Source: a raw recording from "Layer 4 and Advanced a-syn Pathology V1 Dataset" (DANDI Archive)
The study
Alpha-synuclein preformed fibrils, which seed Lewy-like aggregates, were injected into mouse primary visual cortex (V1), and neuronal calcium was imaged there in living mice: layer 4 at 3-6 months, and a Thy1-jRGECO1a group at 11-13 months, an advanced stage. The files do not say whether this mouse got fibrils or was a control.

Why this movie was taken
One of many runs collected to follow V1 activity; this is a visual stimulation run (labelled DG, read as drifting gratings) at 11 months. Stimulus times are not stored. Two-photon imaging of jRGECO1a, a red calcium indicator in excitatory neurons, brighter when they fire; it does not label aggregates. Left: fluorescence. Right: rise above each pixel's 30th percentile in this clip, 0% black to +66% white; fine speckle is noise, embossed edges are tissue motion. Clip 0-59.6 s, 150 frames, 0.4 s apart, each averaging 4 raw frames (10 Hz), from the later part of the run (raw frames 822-1421 of 1500). Rigidly aligned (largest shift 4 px), smoothed in time and space. Scale not recorded; view may be rotated or mirrored. Not chosen for its content; may be uneventful.

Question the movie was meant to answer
Do neurons in this field change their calcium signal during the run, and if so where, when, and singly or together?

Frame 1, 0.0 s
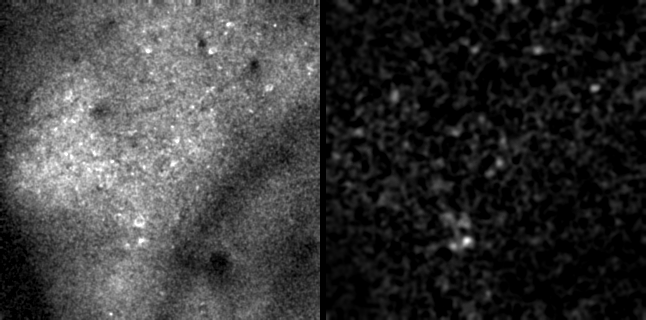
These are excitatory neurons of mouse primary visual cortex, seen among the dense dendrites and axons they share. They carry jRGECO1a, whose fluorescence rises when spikes open voltage-gated channels and calcium enters the cell. In Thy1-jRGECO1a lines the somatic signal halves in about 110-180 ms (PMC6181368), so at 0.4 s per frame a burst appears as one brief event, not as separate spikes, and a signal held for seconds needs continued firing. In healthy V1, drifting gratings excite sparse, orientation-tuned subsets of cells; the run can test whether such activity persists at 11 months, though neither treatment nor stimulus times are known here.

A few somata stand out from a diffuse neuropil haze, some as rings because the indicator is largely kept out of the nucleus. The dark oblique band and round gaps are probably blood vessels or their shadows, where there is no labelled tissue or light is absorbed.

As the clip opens, most of the population sits near its baseline, while one small group below the bright neuropil is already raised: two compact spots are strongest, with fainter signal around the ringed soma just above. That suggests neighbouring cells active together or still decaying from earlier firing, although one cell and its processes could account for part of it. Weaker isolated spots elsewhere are hard to separate from noise.

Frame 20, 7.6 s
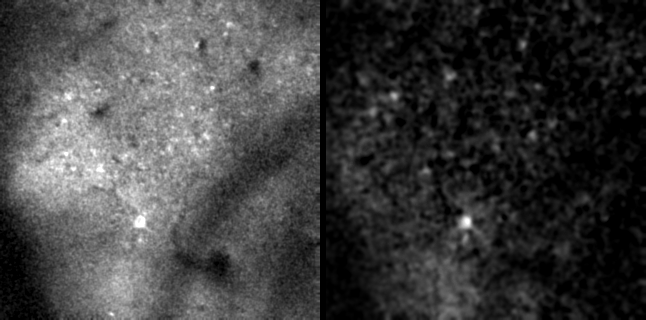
One excitatory neuron has probably fired a strong burst by 7.6 s, raising calcium in its soma and proximal dendrites. The soma ringed at 0.0 s fades into the haze by 0.8-1.2 s, reappears as a faint ring at 6.4 s, then becomes a bright filled body with fine processes radiating from it, its signal up by about 60%. The rise begins while the tissue is still in its usual plane; from 7.2 s the fine structure of the field changes, so a real shift of the plane then adds to it. The filled centre could therefore be a plane missing the nucleus rather than extra calcium. The early loss of the ring, by contrast, came without such a shift and fits calcium clearance in a cell that is dim at rest.

Meanwhile, spots in the upper and central field rise at different times. One central cell is active at 3.2-4.4 s and a neighbour from about 4.8 s, strongest at 5.6 s, which favours sparse, separate firing. The diffuse neuropil signal also rises across the field at 2.4 and 6.4 s, so the shared axons and dendrites are active in brief waves too, though whether gratings drove either is unknown.

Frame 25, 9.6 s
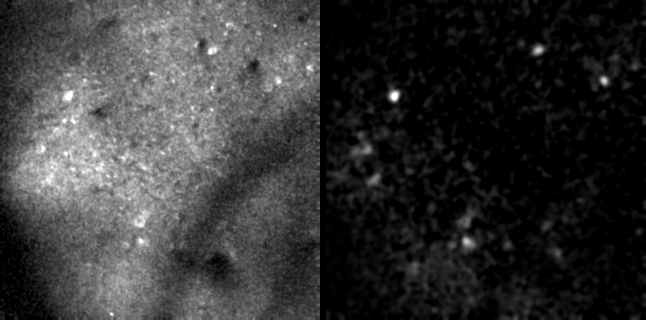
Several excitatory neurons in separate parts of the field probably fire within about two seconds, with staggered onsets. The burst soma peaks at 8.0-8.4 s and fades by 9.6 s, falling slowly enough that its firing probably tapered rather than stopped at once. A process running up from it stays visible as it dims.

Meanwhile, a cell at the upper edge of the bright neuropil and another far across the field rise by 8.0 s. Both stay raised through 9.6 s, longer than one brief burst should last, so firing was probably sustained or repeated. A neuron at the inner edge of the bright neuropil also brightens strongly at 8.0-8.4 s and is gone by 10.0 s. Another, beside a round vessel gap, rises only at 9.2-9.6 s. A shared grating could recruit scattered cells like this, but the timing is unknown.

The tissue is still out of its usual plane at 8.0 s and back in it by 8.8 s: the burst soma becomes a ring again and the spot below it returns. Focus may therefore exaggerate the early part of the soma's decay. The upper-edge and far cells stay bright after the plane has recovered, making their calcium rise more convincing.

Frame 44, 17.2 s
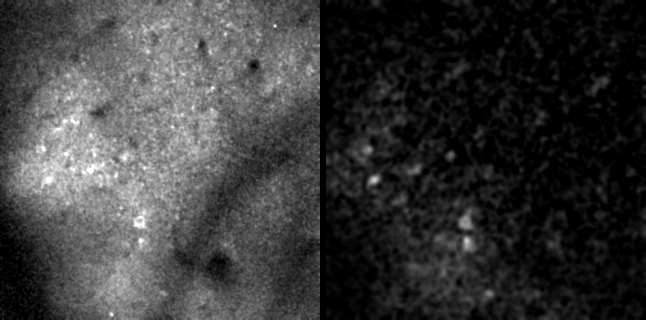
Firing in these excitatory neurons remains sparse and staggered until a near-quiet field at 15-16 s, then a local group rises together. The cell above the bright neuropil dims by 10.8 s and is lost by 12.0 s, while the far cell stays raised at 12.0 s, so they did not switch off together. The earlier burst soma probably fires again, bright at 10.8-11.2 s, and a compact neighbour level with it peaks near 11.6 s and is nearly gone by 13.6 s, too long for one brief burst at this indicator's speed.

A soma right next to the far cell overlaps with it at about 12-13.6 s, then brightens alone by 16.0 s with a short process beside it, so these are probably two neighbours with partly shared firing.

From 16.8 to 17.2 s the ringed soma, the spot below it and several spots in the bright neuropil rise together. Diffuse neuropil signal rises too, but the fine structure of the tissue keeps its pattern, so genuine shared recruitment explains this better than a change of depth. The ring brightened without the spot at 10.8 s, suggesting separate structures. The neuropil also swelled briefly near 10.6 and 14.6 s, the latter with hardly any soma active, so its rises are not simply the sum of the visible cells.

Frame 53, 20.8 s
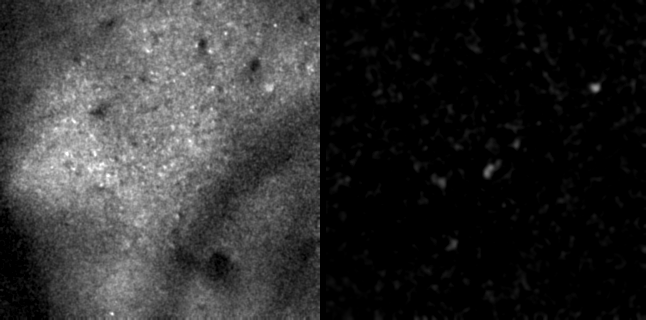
The group that rose at 17.2 s keeps signalling, but its members peak and fade in a staggered order. The ringed soma and the spot below it are still raised at 17.6 s; by 18.4 s that spot has begun to dim while a compact neighbour beside it has brightened and the soma is still visible. These are probably three separate structures, or parts of cells, sharing some input. The soma is nearly lost by 20.0 s, after its neighbours began to fall, and the tissue stays in the same plane, so this is calcium clearance as firing stops.

Beside the vessel band, an oblique structure is raised from 18.4 to 20.8 s, its brightest part passing from one end to the other. With the plane steady, this could be two neighbouring cells active in turn or segments of one dendrite; the frames cannot decide.

An upper cell peaks near 19.2 s and fades, while another below the round vessel gap rises from 19.6 s and stays raised at 20.8 s. Their opposite courses favour separate firing.

The diffuse neuropil signal peaks again at 18.4 s, after peaks near 2.4, 6.4, 10.6 and 14.6 s. Rises about every 4 s could be responses to a regularly repeated stimulus, probably the gratings, but no stimulus times confirm it.

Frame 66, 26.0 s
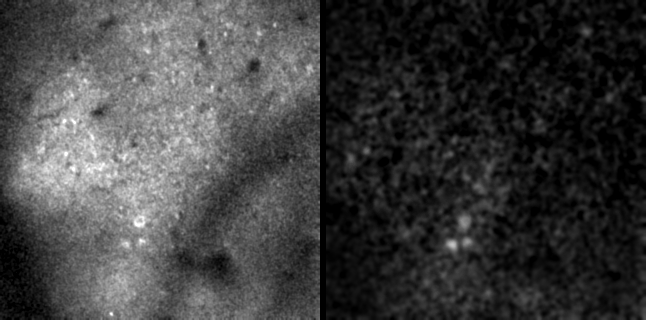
Two groups of neurons signal in turn, and the ringed soma's trio is again active together. After a near-quiet field at 21.6 s, three spots along the edge of the bright neuropil nearest the vessel band rise together at 22.4-23.2 s, with the next diffuse neuropil rise, and are gone by 24.4 s. The ringed soma is rising by 22.8 s and the spot below it by 23.2 s; they persist at 24.4 s when haze is low, and peak near 25.2 s. Their survival as other spots fade, in an unchanged tissue plane, makes real firing the best reading and supports local co-activity.

By 26.0 s the soma and lower spot dim while the compact neighbour beside that spot becomes the strongest. It also outlasted them at 18.4-19.2 s, so this member may tend to follow. It is not the neighbour that followed the soma at 11.6 s, which lies level with the soma, so two late turns are too few to call a fixed order. Shared visual drive or local connections could produce the overlap.

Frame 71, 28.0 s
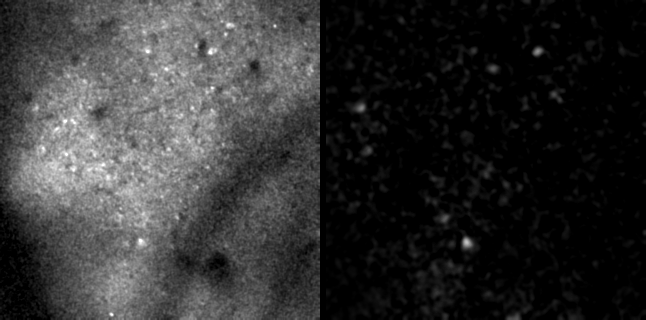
Two adjacent structures in the ringed soma's group hand over activity, probably as separate firing. The compact neighbour stays strongest through 26.8 s, matches the spot below the soma at 27.2 s and is nearly gone by 28.0 s, while that lower spot becomes the strongest. Opposite courses so close together, in a steady tissue plane, are hard to explain by focus. This reverses the order at 18.4 s, so there is no fixed sequence here and no sign of a stereotyped local chain.

The ringed soma falls over about 1.2 s, from 26.0 to 27.2 s. That is slower than the indicator itself, which halves in under 0.2 s in these mice (PMC6181368), so firing tapered off and no loss of focus is needed.

Elsewhere, two upper spots rise at 26.0-26.4 s as the neuropil swells once more on its 4 s rhythm; from 27.2-27.6 s, a cell at the far edge of the bright neuropil and another beside an upper vessel gap take over as the haze falls. Staggered firing fits best.

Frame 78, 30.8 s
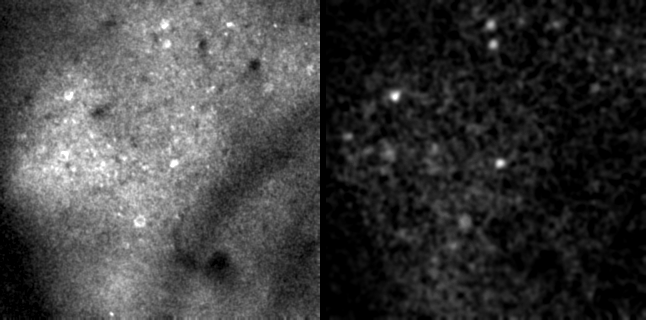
After a brief lull, several separate excitatory neurons probably start firing one after another. The spot below the ringed soma fades by 28.8 s, when the field is near baseline. By 29.6 s, before the haze rises, a cell in the upper bright neuropil brightens and keeps strengthening through 30.8 s, suggesting continued or repeated firing. A small spot beside it is gone by 30.4 s.

In the upper field, a cell with a short process below it at 29.6 s becomes strong at 30.0-30.4 s, then dims as its neighbour just above rises at 30.8 s. A cell near the vessel band rises only from 30.4 s. These staggered onsets favour separate firing over one population burst.

The ringed soma returns as a crisp ring and climbs to nearly 30% above its baseline by 30.8 s, probably the start of renewed firing. The spreading haze arrives on the same roughly 4 s rhythm as before, which fits shared neuropil activity; the tissue pattern changes only slightly, so depth plays at most a small part.

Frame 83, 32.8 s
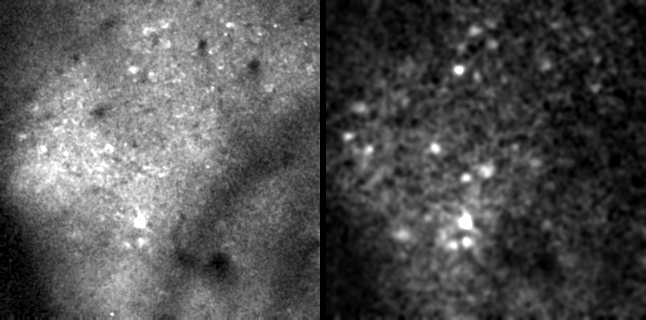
The ringed soma and its neighbours probably fire together here, the clearest local co-activity so far. The soma strengthens at 31.2 s while still a crisp ring. By 31.6 s two compact spots below it and one beside it have joined, and all four persist through 32.0 s, when haze is lowest. Shared visual or local input could recruit such a cluster, though some spots may be its own dendrites.

Other cells take separate courses. The upper neuropil cell is nearly gone by 32.0 s, as expected when firing stops, and the cell near the vessel band gives way to signal just beside it at 31.6 s. A cell in the upper field rises from 32.4 s.

At 32.8 s the soma becomes bright and filled as activity spreads across the field: about 20 of 69 other sites stand above their surroundings, against a handful before, and the diffuse neuropil signal jumps by about 15%. The tissue pattern is largely kept, so this is probably genuine broad recruitment, with a small focus change at most.

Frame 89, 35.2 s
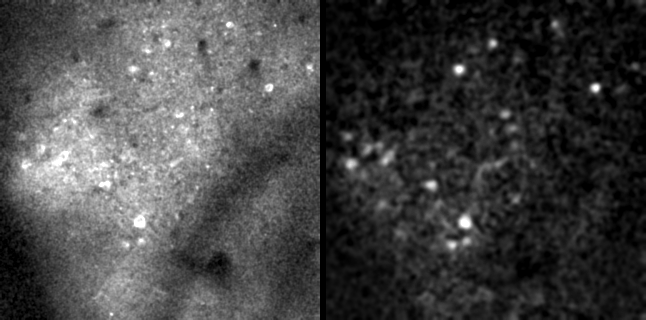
The field is in its broadest activation so far, with many excitatory neurons and the neuropil raised together from 32.8 to 34.8 s. At its height some 20-24 of 69 sites outside the ringed soma's group stand above their surroundings and the diffuse signal is up by as much as about 20%. The tissue keeps most of its fine structure, slipping slightly at 34.4 s, so shared drive is more likely than a focus artefact. Strong visual drive or a change of arousal could do this; neither was recorded.

The ringed soma keeps firing, raised since 30.8 s, far longer than one indicator decay. Its body is largest at 33.2-33.6 s, with signal spreading into its proximal processes, and is still bright at 35.2 s after the haze has fallen. The spot below it dims after 34.0 s, while the compact neighbour fades and returns by 34.8 s, so even within the cluster the members differ.

From 34.4 s a thin, bent process appears above the soma and is weaker at 35.2 s. It could be a dendrite filled with calcium by back-propagating spikes, but no continuous link to this cell is visible.

Individual peaks remain staggered inside the wave: a cell in the bright neuropil peaks near 33.6 s and fades, another above the ringed soma rises from 34.4 s, an upper cell holds throughout, and one beyond the upper vessel gap rises suddenly at 35.2 s.

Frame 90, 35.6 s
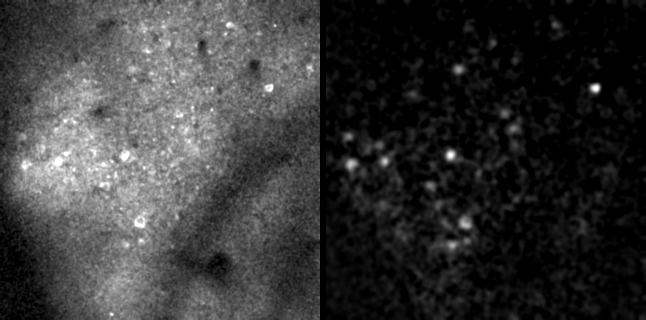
One excitatory neuron at the inner edge of the bright neuropil bursts here, as the ringed soma's group and the field-wide activation wind down. The neuron is barely above the haze at 35.2 s and is the strongest signal in the central field 0.4 s later. Calcium entry during a burst can raise jRGECO1a that fast, and the tissue keeps its fine structure across the step, so a depth shift is not needed. The same cell brightened at 8.0-8.4 s and more weakly at 17.2 s, so it is a repeat responder. Its rise while most neighbours fall shows that it is driven separately from them.

The ringed soma turns from a filled body back into a ring as its signal falls, which fits calcium leaving a cell whose nucleus holds little indicator. The bent process, already weaker at 35.2 s, is now gone. In Thy1-jRGECO1a mice the indicator halves in about 0.1-0.2 s (PMC6181368), so this fade is no faster than ordinary calcium clearance. The cell beyond the upper vessel gap stays strong while several others dim, which supports real firing there.

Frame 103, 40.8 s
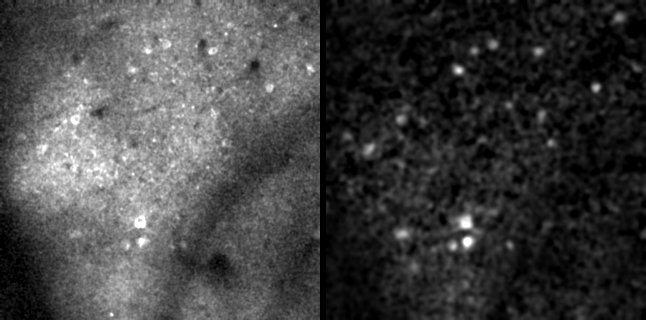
The burst of the neuron at the inner edge of the bright neuropil peaks at 36.0-36.4 s, when haze is nearly absent, with hints of short processes leaving its body. It dims by 37.2 s and is lost by 38.4 s, a fall slower than the indicator alone, so its firing probably tapered off. Meanwhile, an upper cell peaks near 37.2-37.6 s, fades by 39.2 s and rises almost alone at 40.0 s, so it probably fired twice. Between these, at 38.4-38.8 s, the neuropil swells across the field with hardly any soma active, again about 4 s after the previous regular peak.

The ringed soma's group, nearly silent from 37.2 s, then becomes active together. The spot below is faintly raised at 40.0 s; by 40.8 s it, the filled soma, a compact neighbour and a more distant cell are all bright. Several upper somata and the haze rise in the same step. Shared input could recruit them all, and since the tissue pattern hardly changes, the overlap is probably real.

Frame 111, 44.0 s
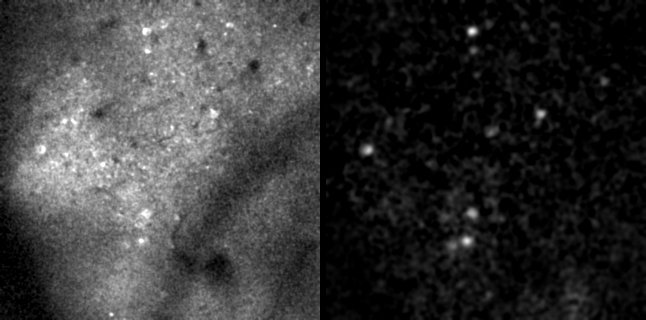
The ringed soma's group stays active after 40.8 s: soma, lower spot and compact neighbour are all still bright at 41.2 s as the haze falls, which supports shared firing. The soma then loses most of its signal by 42.0 s while the lower spot persists a little longer, consistent with calcium being cleared as firing stops. The two small spots later trade places, the neighbour stronger at 43.6 s and the lower spot at 44.0 s, as they did before.

Near the vessel band, a spot peaks at 42.8 s with a faint process leading to another above it, which outlasts it at 43.6 s and is fading by 44.0 s. This could be one cell and its dendrite crossing the plane, since the fine structure of the tissue really does change from 42.8 to 43.6 s before settling back. The same shift makes the trade between the two small spots less certain.

By 44.0 s scattered cells are active against low haze: an upper cell strengthening since 43.6 s, a cell at the far edge of the bright neuropil, one toward the vessel band, and a spot just above the ringed soma, probably a different cell. Sparse firing continues.

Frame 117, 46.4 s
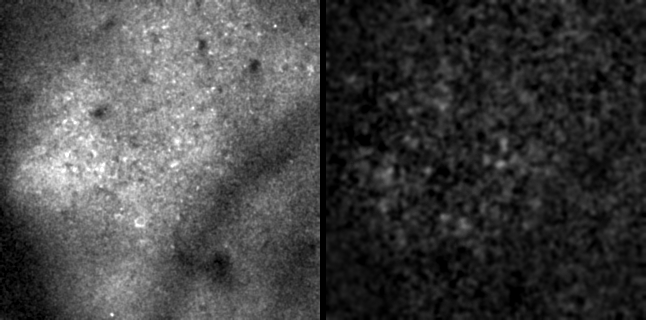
Five excitatory neurons or their processes, scattered across the field, are active together at 44.4 s and then fall silent at different times. Haze stays low until 45.6 s and the tissue is back in its usual plane, so this overlap is good evidence of shared recruitment, though whether a grating caused it is unknown. The spot just above the ringed soma and the one below it peak at 44.4 s, are dim by 45.2 s and gone by 45.6 s, while a cell toward the vessel band dims at 45.2 s. The upper cell and the far-edge neuropil cell stay strong through 45.2 s, so they probably fired longer. A weaker spot just above a round vessel gap joins only at 44.8 s.

The two long-lasting cells are already dimming at 45.6 s and are lost at 46.0-46.4 s, consistent with calcium clearance after firing stops. Haze then spreads and the ringed soma returns as a crisp ring with a small calcium rise. The fine structure stays in place, so this is probably another neuropil response, on the roughly 4 s rhythm, with weak drive to the soma, rather than a depth shift or a population burst.

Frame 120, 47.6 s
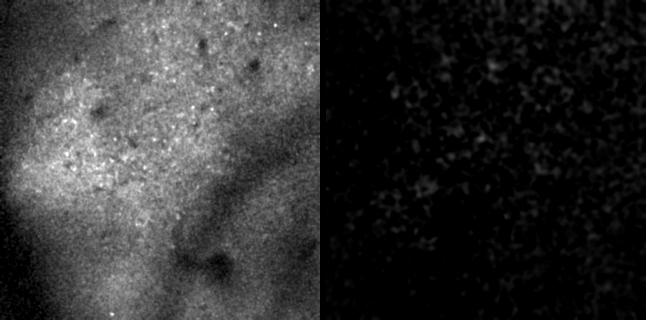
The imaged excitatory neurons enter a lull, with no clear new burst. Two or three weak spots at the edge of the bright neuropil nearest the vessel band are raised at 46.4-46.8 s, weaken by 47.2 s and are nearly lost by 47.6 s. That pace fits modest firing that tapers off and calcium clearance. Cells at this edge also rose with the neuropil at 22.8 and 30.8 s, so they may share its drive. A small spot at the upper edge of the bright neuropil, faint from 46.8 s and dimming by 47.6 s, is too weak to call a burst.

The ringed soma is visible until 46.8 s and then largely lost as its slight calcium signal falls, as expected of a cell that is dim at rest. The tissue keeps its fine structure, so the quiet at 47.6 s is a real drop in activity rather than cells leaving the plane. It could be a gap between gratings or an ordinary pause in sparse firing.

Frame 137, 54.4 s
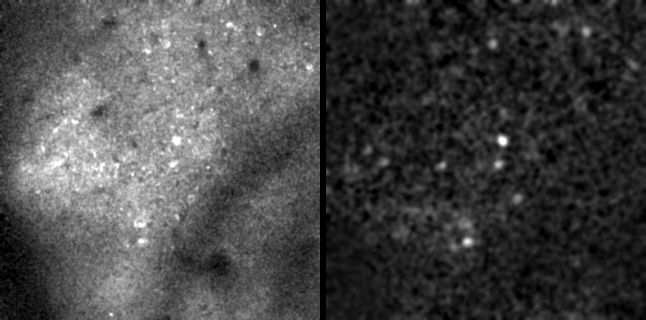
The lull ends with one excitatory neuron firing alone. The cell beside an upper vessel gap is bright at 48.8-49.2 s against almost no haze, and its signal is weak by 50.0 s. It rises again, more modestly, from 51.2 s with a peak near 52.8 s, so it probably fired twice.

A neuron in the central field, between the bright neuropil and the vessel band, then probably fires twice. It rises from 50.4 s with a neuropil swell, is strongest near 51.2 s, dims by 52.0 s as a cell nearer the vessel band is active, is nearly lost at 53.2-53.6 s and returns as the strongest signal at 54.4 s. It was also active at 5.6 and 22.8 s. A spot just below it, weak at 53.2 s while the neuron itself is faint, follows a separate course and may be another cell.

At 54.4 s the spot below the ringed soma is also bright, but the soma rises less despite a crisp body, so this is not the group's full co-activation. Haze rises field-wide in the same step, again about 4 s after the last regular peak, and the tissue stays in plane, so the overlap probably reflects shared drive.

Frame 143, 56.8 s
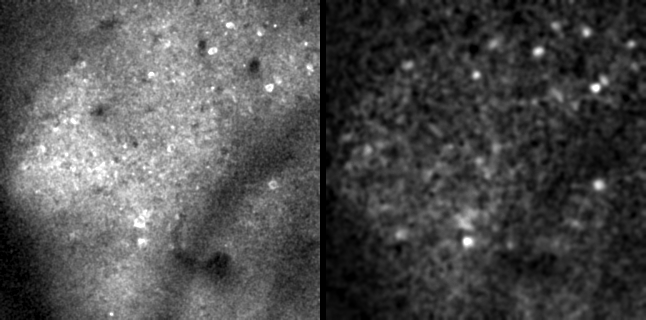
Activity passes from the central neuron to cells in the upper field and across the vessel band, while the spot below the ringed soma probably keeps firing. That spot stays bright for the full 2.4 s, even from 55.2 to 56.0 s when the soma is dark. This is longer than one brief burst should last and strengthens the case that it is a separate cell or process.

The central neuron holds until 54.8 s, is weaker at 55.2 s and mostly gone by 55.6 s. That pace is compatible with calcium clearance, but the tissue is truly out of its usual plane at 55.2-55.6 s, so part of the loss may be focus. A cell across the vessel band rises at 55.2 s and one in the upper field at 55.6 s, and both persist once the plane has recovered at 56.0 s, so their firing is convincing. Several upper cells join at 56.0 s, then diverge: one dims by 56.8 s as another beside a vessel gap strengthens, favouring separate firing.

At 56.8 s activity broadens: about 20 of 69 sites stand above their surroundings, haze rises, and the ringed soma returns with a clear calcium rise. The plane is steady here, so this is probably a second, briefer field-wide recruitment like that at 33-35 s.

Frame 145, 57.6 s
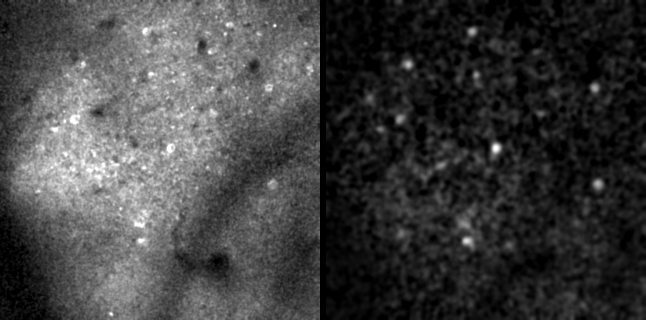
A second central neuron, about one soma away from the one that fired at 54.4 s, now bursts. Its ringed body is visible at 56.8 s and brightens sharply by 57.2 s while the haze barely changes; it is the strongest signal in the central field at 57.6 s as the haze falls. The first neuron was a filled body a little nearer the vessel band and stays dark, so these are neighbours firing at different times rather than one cell firing again. A cell in the upper bright neuropil also rises from 57.2 s, more weakly.

Other excitatory neurons are winding down after the broad activation at 56.8 s. Two upper cells fade sharply by 57.2 s, while the cell beside a vessel gap and the one across the vessel band stay strong until then and dim by 57.6 s, consistent with calcium clearance at staggered times. The spot below the ringed soma finally weakens too, after more than three seconds raised.

By 57.6 s another upper cell appears as the haze drops. The tissue plane is steady, so its onset probably reflects firing.

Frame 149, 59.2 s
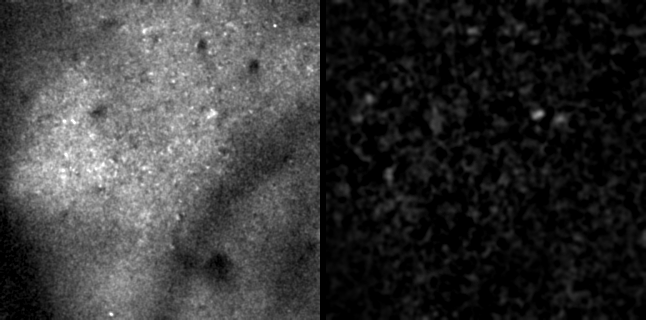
The field winds down toward quiet at the end of the clip, while one neuron beside the vessel band runs against the trend. The second central neuron's signal falls step by step from 57.6 s and is nearly lost by 59.2 s, and the spot below the ringed soma dims similarly and is gone by 59.2 s. Both halve over roughly 0.8 s, slower than the indicator's own decay, so their firing probably tapered off rather than stopped at once; a slight change in the tissue from 58.4 s may contribute. The cells beside the upper vessel gap and across the band drop sharply by 58.0 s, with the plane steady, as expected when firing stops.

The other cells end at different times: one in the upper field and one at the upper edge of the bright neuropil stay raised until 58.4 s, then fade by 59.2 s. Meanwhile, the cell near the band, the same one active at 44.4 s, is faint at 57.6 s, strengthens through 58.8 s and holds, joined then by a weaker spot nearer the band. With haze low, its gradual rise probably reflects firing. Staggered, sparse activity persists to the end.

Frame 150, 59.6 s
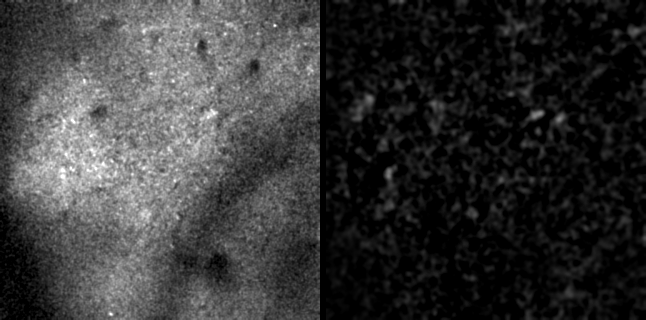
The neurons change little in this last 0.4 s, and the clip ends in sparse, weak activity. The cell beside the vessel band stays raised, perhaps just starting to dim, and its weaker companion nearer the band persists with it. Both have now lasted beyond a single frame while haze is low, which modestly supports firing. A spot in the bright neuropil and two at its upper outer edge also persist, but their small differences from 59.2 s are close to the flicker, which is stronger in this final frame, and are not clear new bursts. The ringed soma's group stays silent.

Over the minute, these excitatory neurons signalled mostly singly and in staggered turns, with probable local co-activity around the ringed soma, best supported at 24.8-25.2, 31-32 and 40.8-41.2 s. Two broader activations, at 32.8-34.8 and 56.8-57.2 s, came while the tissue plane was largely steady; clear plane shifts were confined to about 7.2-8, 43 and 55.4 s. The neuropil swelled about every 4 s from 2.4 to 54.6 s, which may follow the gratings. Without stimulus times or treatment identity, neither tuning nor an effect of alpha-synuclein pathology can be inferred.

